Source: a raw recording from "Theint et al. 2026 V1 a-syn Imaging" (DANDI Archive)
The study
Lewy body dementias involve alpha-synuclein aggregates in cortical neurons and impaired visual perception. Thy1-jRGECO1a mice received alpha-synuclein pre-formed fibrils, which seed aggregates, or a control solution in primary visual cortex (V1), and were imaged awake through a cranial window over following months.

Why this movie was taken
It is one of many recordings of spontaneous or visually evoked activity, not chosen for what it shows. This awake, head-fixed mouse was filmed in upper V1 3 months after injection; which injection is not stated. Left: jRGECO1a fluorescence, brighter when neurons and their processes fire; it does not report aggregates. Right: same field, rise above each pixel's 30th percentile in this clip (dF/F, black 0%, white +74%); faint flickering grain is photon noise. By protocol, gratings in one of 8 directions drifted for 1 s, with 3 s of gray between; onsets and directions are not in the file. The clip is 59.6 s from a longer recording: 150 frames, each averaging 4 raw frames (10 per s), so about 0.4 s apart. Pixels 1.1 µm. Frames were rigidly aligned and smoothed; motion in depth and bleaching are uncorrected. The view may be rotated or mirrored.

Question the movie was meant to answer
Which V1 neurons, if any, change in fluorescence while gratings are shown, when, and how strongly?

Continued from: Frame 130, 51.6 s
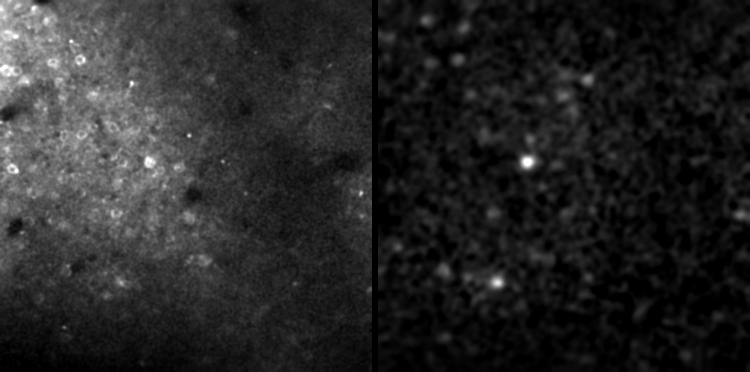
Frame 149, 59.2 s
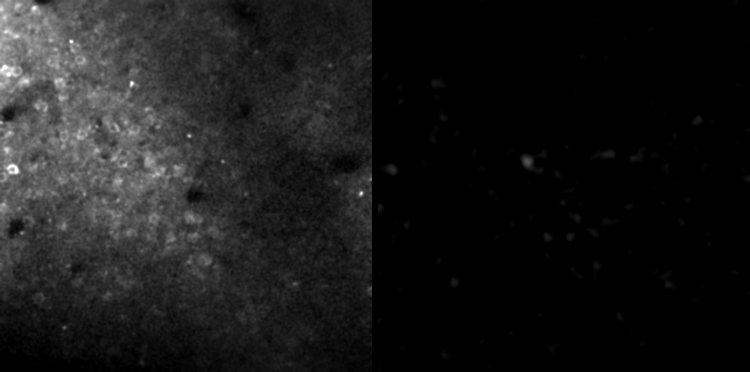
Single pyramidal neurons keep taking brief turns, and the clip approaches its end in another deep lull. As the near-vessel soma loses its signal by 52.4 s, the upper ring flares at 52.0–52.4 s and a different ring-shaped cell in the bright tissue bursts to the top of the scale at 52.4 s. The upper ring's rises at 43.2–44.0, 48.0 and 52.0 s fit the grating cycle, so a visual response is plausible. The near-vessel soma flares again at 56.4–56.8 s and at 58.8 s. Counted from 34.0 s, its flares are separated by 0.8 to more than 6 s, so irregular, perhaps spontaneous, bursting is the better reading.

A ring-shaped cell in the lower bright tissue, modestly raised at 52.8–53.2 s, is strongest at 58.0 s. Its ring was already sharp at 51.6 s without such a rise, so focus alone is unlikely to explain it and intense spiking is likely. The cell that burst at 52.4 s and a soma beyond the vessel rise with it, perhaps through shared input. The brightest resting ring has one more isolated rise at 54.8 s.

At 54.0 and 59.2 s even dim tissue drops below baseline and many rings blur, again favouring depth motion or a brightness change. At 59.2 s the near-vessel soma remains weakly raised as its last burst clears. Without stimulus times, no single rise can be assigned to a grating.

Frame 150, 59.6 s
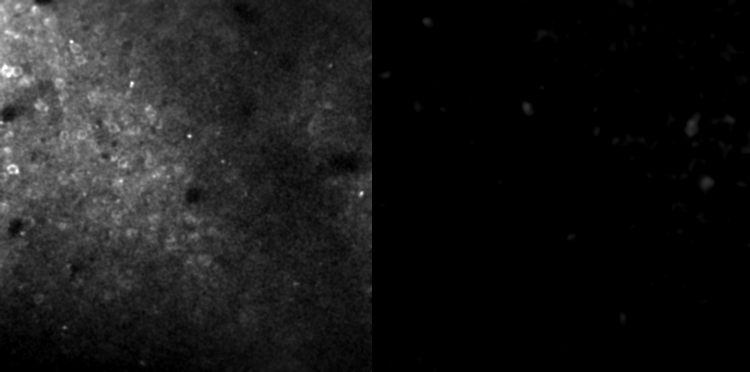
The lull persists as the weak activity changes hands: the soma near the central vessel loses its signal within one frame, the brightest resting ring loses its faint rise, and a different cell higher along the edge of the bright tissue becomes modestly raised. Calcium clearance readily explains the two losses. However, the newly raised cell's ring sharpens as the near-vessel soma blurs, so a depth shift may account for much of its rise.

Two soma-sized spots also rise in the dim tissue beyond the central vessel, near another probable vessel, with a scatter of fainter signals around them, while most of the bright tissue stays at or below baseline. Local firing could do this, but so could a slight tilt of the brain.

None of these rises approaches the earlier strong flares. The clip thus shows sparse firing that keeps changing hands, with a few neurons returning repeatedly. A few, such as the upper ring, return near multiples of 4 s as gratings would predict, but most strong bursts keep no such rhythm, so evoked and spontaneous firing are mixed here.

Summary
Pyramidal neurons in upper V1 fire sparsely and in turn; spikes admit calcium, jRGECO1a brightens, and clearance dims it again. The clip opens quiet. From 1.2 s, single somata or small scattered groups rise, most for one or two frames, separated by lulls such as 10.0 and 19.6 s.

Some neurons stay active longer, probably through repeated spiking. An upper-left corner soma (5.6–6.8 s) fires again with a second corner cell and two lower cells from 12.0 s, and both corner cells and the lowest cell return at 18.4 s. The brightest resting ring is active at 2.4, 6.8–8.0 and 17.2–18.8 s, and a soma in the dim lower tissue returns between 20.8 and 28.8 s.

Strong flares follow in the lower-border ring (31.6–32.0 s, after one at 10.8 s), a near-vessel soma (34.0, 34.8, 36.0 s and later), a middle neuron (42.4–43.2 s) and others at 48.0, 52.4 and 58.0 s. Their fast fading fits the short decay of Thy1-jRGECO1a signals (half-decay about 0.1–0.2 s, PMC6181368). Field-wide rises and drops add to many weaker changes; depth motion, a brightness change or visually driven neuropil could cause them. The clip ends in a lull.

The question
The movie answers this partly. It shows which neurons change, when and roughly how strongly; several pass the +74% display limit, so peak sizes on that scale are unknown. It also suggests that gratings drive a small minority. Of 270 soma-sized spots, 23 fluctuate distinctly at exactly 4.0 s, the grating cycle, against 2–7 at nearby periods (15 against 0–8 once field-wide brightness and sharpness are removed). In a recording without gratings from the same mouse, 1 of 218 does; four other grating recordings all show the excess. Strong events also cluster near multiples of 4 s: 47 of 227 fall in one tenth of the cycle, about twice chance. The upper ring is the best single candidate (16.0, 24.4, 28.0, 31.6, 39.6, 43.2, 48.0 and 52.0 s), skipping some cycles as a direction-selective cell might. Most strong bursts keep no such rhythm. The group at 12.0 s is a poor candidate, because its cells had fired about 6 s earlier and three return about 6 s later. Without onset times and directions, no single rise can be assigned to a grating, and no cell can be called unresponsive.

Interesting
1. Two corner cells and two lower cells, hundreds of micrometres apart, tend to fire together (mean pairwise correlation 0.61). Subsets of them are active around 6, 12 and 18.4 s, and weakly at 42.4 s, which does not fit the grating cycle. A recurring ensemble or a change in brain state could explain this; confidence is moderate for co-firing, low for cause. Longer gray-screen recordings with pupil and running data would test it.

2. The brightest resting ring is also active. High expression or raised resting calcium could explain its steady brightness; that it fires is fairly secure, the cause unknown. A calcium-independent reference fluorophore or lifetime imaging of a suitable calcium sensor could separate these, and comparing injected groups could show any link to disease.

3. Neurons in the dim tissue also fire strongly (12.0 and 28.0 s), so weak labelling does not mean inactivity. The dimness may reflect lower expression, depth or window clarity; confidence is moderate for firing, low for cause. A depth stack and post-mortem sensor staining would help, and low baselines may inflate dF/F there.

